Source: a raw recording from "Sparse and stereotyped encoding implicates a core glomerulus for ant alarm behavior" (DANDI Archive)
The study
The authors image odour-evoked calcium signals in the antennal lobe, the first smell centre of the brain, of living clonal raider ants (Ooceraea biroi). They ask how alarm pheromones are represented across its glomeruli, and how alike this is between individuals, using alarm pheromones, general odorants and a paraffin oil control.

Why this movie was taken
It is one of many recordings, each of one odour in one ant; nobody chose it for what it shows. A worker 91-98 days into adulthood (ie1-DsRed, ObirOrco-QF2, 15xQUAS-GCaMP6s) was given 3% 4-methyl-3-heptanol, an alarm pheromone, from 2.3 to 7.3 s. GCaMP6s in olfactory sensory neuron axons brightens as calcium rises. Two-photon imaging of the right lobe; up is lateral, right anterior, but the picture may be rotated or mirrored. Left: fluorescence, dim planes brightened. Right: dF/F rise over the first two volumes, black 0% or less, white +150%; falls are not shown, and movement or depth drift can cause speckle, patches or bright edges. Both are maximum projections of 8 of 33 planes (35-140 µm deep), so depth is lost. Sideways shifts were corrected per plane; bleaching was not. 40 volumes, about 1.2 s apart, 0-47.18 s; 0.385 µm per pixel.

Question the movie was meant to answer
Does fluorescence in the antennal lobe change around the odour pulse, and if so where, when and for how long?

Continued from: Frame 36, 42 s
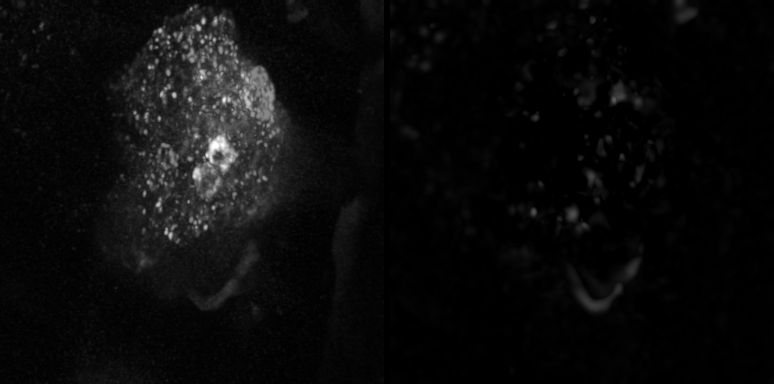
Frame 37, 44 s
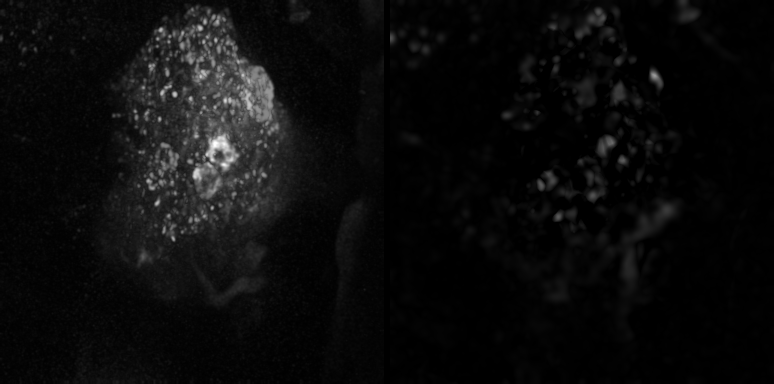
The brain swings back toward its branched position about 36 s after the odour ended, and no new response begins. The compact spot that rose at the end of the pulse is now near baseline. The forked structure opens its branches as its crescent leaves the dF/F map. In the same volume, diffuse lower-lobe signal, a blurred patch at the nearby margin, the patch on the large compartment's outer edge and the granular cluster return. This repeats the recovery at 33 s, so reversible depth change again explains it better than many axons refilling with calcium together.

The returning patches around the central glomeruli and in the granular cluster are ringed or split by dark seams, as shifting dense label would be. The smooth patch that filled one side of the dimmer central glomerulus after the odour does not recover with them, so its calcium has probably cleared.

The small lower granular spot left at 42 s dims sharply while a neighbour brightens, so it too was probably shifting label. The candidate site remains weakly raised.

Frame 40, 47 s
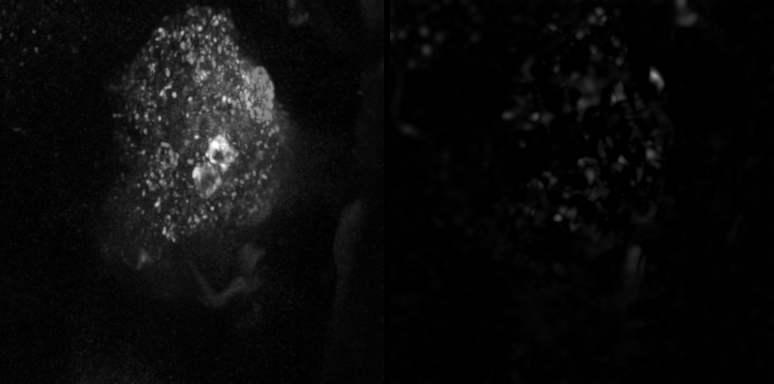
The two prolonged responses have ended as the recording closes, 38 to 40 s after the odour: the compact spot is at about 5% and the patch on the dimmer central glomerulus is nearly back to baseline. Bleaching lowers dF/F late in the movie and may exaggerate the last part of this decline.

The brain makes one more swing. The forked structure is a bright crescent at 45 s and reopens at 46 s, when one arm, the margin hook and diffuse lower-lobe signal rise together. By 47 s that signal has nearly gone although the branches stay open, so the branched outline alone does not predict it. The patch beside the brighter central glomerulus and the granular cluster also shrink to thin fragments, probably because the tissue now lies closer to its baseline depth. The patch on the large compartment's outer edge persists, but narrow and at a sharp border.

The candidate site inside it is still raised by about 20%, the remainder of the strong, irregular rise that began during the pulse. Overall the pheromone probably drove a few small groups of sensory axons, slowly and for long, rather than the lobe as a whole.

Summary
Olfactory sensory neurons send axons from the antenna into antennal lobe glomeruli, where they synapse onto projection neurons and local interneurons. GCaMP6s reports calcium in these axons, and so the lobe's input. At rest (0 s), two central glomeruli already stood out, densely labelled around their rims. The brain shifted near pulse onset (2.4 s) and kept swinging throughout, making signals vanish and return together (lost at 31 s, back at 33 s; lost at 42 s, back at 44 s). Beneath this, a few small sites rose around the end of the pulse. A small branched patch peaked near 30% at 7 s and was gone by about 13 s. A compact spot between the central glomeruli and the margin rose from 7 s to about 60% at 11 s and fell to near zero by 44 s. A patch on one side of the dimmer central glomerulus rose from 8 s to about 95% at 16 s, then declined, strongly modulated by movement. A candidate beside the large marginal compartment jumped at 5 s, fluctuated up to about 80% until 22 s and was still about 20% at 47 s.

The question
The movie answers this in part: fluorescence probably does change with the odour, at a few small sites and late, starting about 4 to 6 s after the odour was switched on and lasting from about 6 s (branched patch) to 20–30 s (spot and central patch). These three sites light up at the same places and nearly the same times in a second recording of the same odour in this ant. The spot stays nearly flat in a recording of 4-methyl-3-heptanone, so it is not a general effect of odour delivery, whereas the patch is stronger there. No comparable sustained rise begins at any later time. The candidate beside the large compartment is least certain: it starts during the pulse without visible displacement but does not recur in the second recording. There is no widespread response. Limits are movement, bleaching, hidden decreases, the lack of an oil control in this ant, and a diffuse patch near the forked structure, outside the densely labelled glomeruli, that rises and fades on a similar slow course, so slow displacement cannot be fully excluded.

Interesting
1. The responses outlast a 5 s pulse, at two sites by tens of seconds. GCaMP6s decays at about 1–5 per second (20 °C, PMC5138832), so the sensor alone cannot explain it. Odour lingering at the antenna, prolonged firing or slow calcium clearance could. I am fairly confident of the duration at the spot but not its cause. Recording antennal spikes, or measuring the odour at the antenna with a photoionisation detector, would help.

2. The two central glomeruli are bright at rest, mostly at their rims, and lose about 20% of their displayed brightness by 47 s, against about 10% for the lobe. Dense terminals, strong expression or high resting calcium could explain the first; bleaching or depth drift most likely the second. A calcium-independent label in the same axons, and odour-free recordings, would separate these. My confidence in a calcium-based cause is low.

3. The brain moves repeatedly, and the first shift falls near pulse onset. Muscle, gut or haemolymph pumping could drive it, and the odour might alter it. The lobe also moved before the odour in another recording from this ant, so odour is not required. In honeybees, clean air alone activates glomeruli (PMC8691435), so filming the body across odour, oil, air and no-stimulus trials would test both movement and response.

